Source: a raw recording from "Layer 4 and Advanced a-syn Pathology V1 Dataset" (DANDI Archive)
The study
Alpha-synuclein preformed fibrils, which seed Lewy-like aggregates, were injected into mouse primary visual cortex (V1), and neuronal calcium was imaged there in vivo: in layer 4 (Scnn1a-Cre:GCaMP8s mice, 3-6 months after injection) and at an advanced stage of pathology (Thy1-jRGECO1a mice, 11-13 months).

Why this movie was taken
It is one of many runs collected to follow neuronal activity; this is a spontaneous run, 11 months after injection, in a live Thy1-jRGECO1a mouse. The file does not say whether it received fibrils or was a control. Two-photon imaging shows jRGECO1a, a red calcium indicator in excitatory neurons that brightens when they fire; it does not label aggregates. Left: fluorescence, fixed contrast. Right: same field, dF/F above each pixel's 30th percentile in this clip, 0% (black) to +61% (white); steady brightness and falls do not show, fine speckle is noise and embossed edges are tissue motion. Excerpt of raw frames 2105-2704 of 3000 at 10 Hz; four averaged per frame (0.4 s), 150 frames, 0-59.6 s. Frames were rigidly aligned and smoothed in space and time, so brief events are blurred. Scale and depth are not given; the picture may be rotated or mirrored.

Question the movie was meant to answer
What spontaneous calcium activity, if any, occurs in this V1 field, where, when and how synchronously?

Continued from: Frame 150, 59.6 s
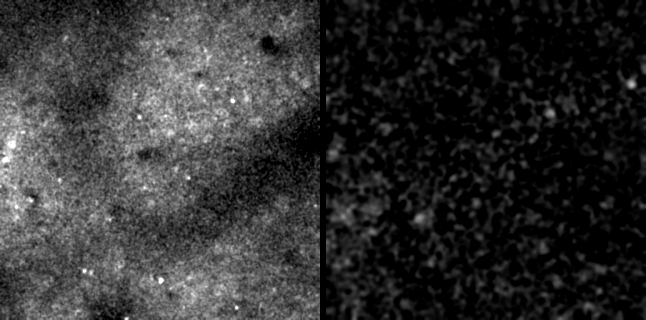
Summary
Excitatory neurons in this V1 patch carry jRGECO1a, so firing admits calcium, brightens the indicator, and is followed by dimming as calcium is cleared. Over 59.6 s, activity appears mainly as small, scattered, compact sites, probably dendrite profiles or small cell bodies. Most are raised for about a second, a few for several seconds; since the indicator loses half its signal in 0.11-0.18 s in other Thy1-jRGECO1a mice (PMC6181368), long ones imply continued firing.

The main event is a shared episode from 24.4 to about 28.8 s. Up to 20 of the hundred most active sites, on both sides of the field, are raised at once (26.0 s), while fluorescence everywhere climbs up to 12% above its usual level. Elsewhere single sites dominate: one right of centre through much of 2.8-7.2 s and again at 46.4-53.2 s, one at 34.0 s, and a bottom site at 54.4, 56.8 and 58.4 s. Near-silent gaps recur, for example at 11.6-12.0 and 30.4-30.8 s.

The diffuse signal also swells and sinks over a few seconds across the whole field (peaks near 7.8, 15.6, 28.0, 32.8, 43.2 s), the four quarters moving together (correlation 0.77-0.93).

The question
Spontaneous activity is present, sparse and mostly staggered, with one episode of loose co-activation. From 24.8 to 27.6 s the number of raised sites exceeds what independently timed sites would reach (about 13), yet onsets spread over a second or more, so it is not one synchronous burst. The smaller shared rises at 13.2 and 50.0 s do not exceed that limit.

Tissue displacement is limited. The fixed texture of inactive tissue weakens clearly only at 15.6-16.0, about 21-23.6 and 42-43 s, where diffuse rises and new sites stay ambiguous; it holds at 8, 24.4-27.6, 32.8, 50 and 58.4 s. Smoothing and 0.4 s averaging hide fine timing. With treatment unknown and aggregates unlabelled, nothing here can be attributed to alpha-synuclein.

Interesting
1. Two left-hand sites rise together at 12.4-14, 24-24.4, 34.8-35.2 and 42-44.4 s, and stay correlated outside the big episode (0.60), though one ends sooner in it. A third site above them ends with the lower one at 30.0 s but is otherwise independent. The pair may be branches of one neuron or cells sharing input. Confidence is moderate that they are coupled, low on how. Volumetric imaging with sparse labelling would trace their connection.

2. The field-wide swells probably sum calcium in many fine processes; neuropil in mouse V1 is coherent over at least 200 micrometres (PMC5519560). Changing blood volume also alters two-photon brightness (PMC12119086). Confidence is moderate that displacement is not the main cause, low to moderate that neuropil firing is. Recording running and pupil alongside a calcium-insensitive fluorophore would separate these.

3. Several sharp puncta stay bright at the same places throughout. They could be lysosomal indicator, seen in these mouse lines (PMC6181368), or autofluorescent lipofuscin in an ageing brain. Confidence is moderate that they are not firing, low on identity. Spectral imaging and LAMP1 staining of the same field would test this.

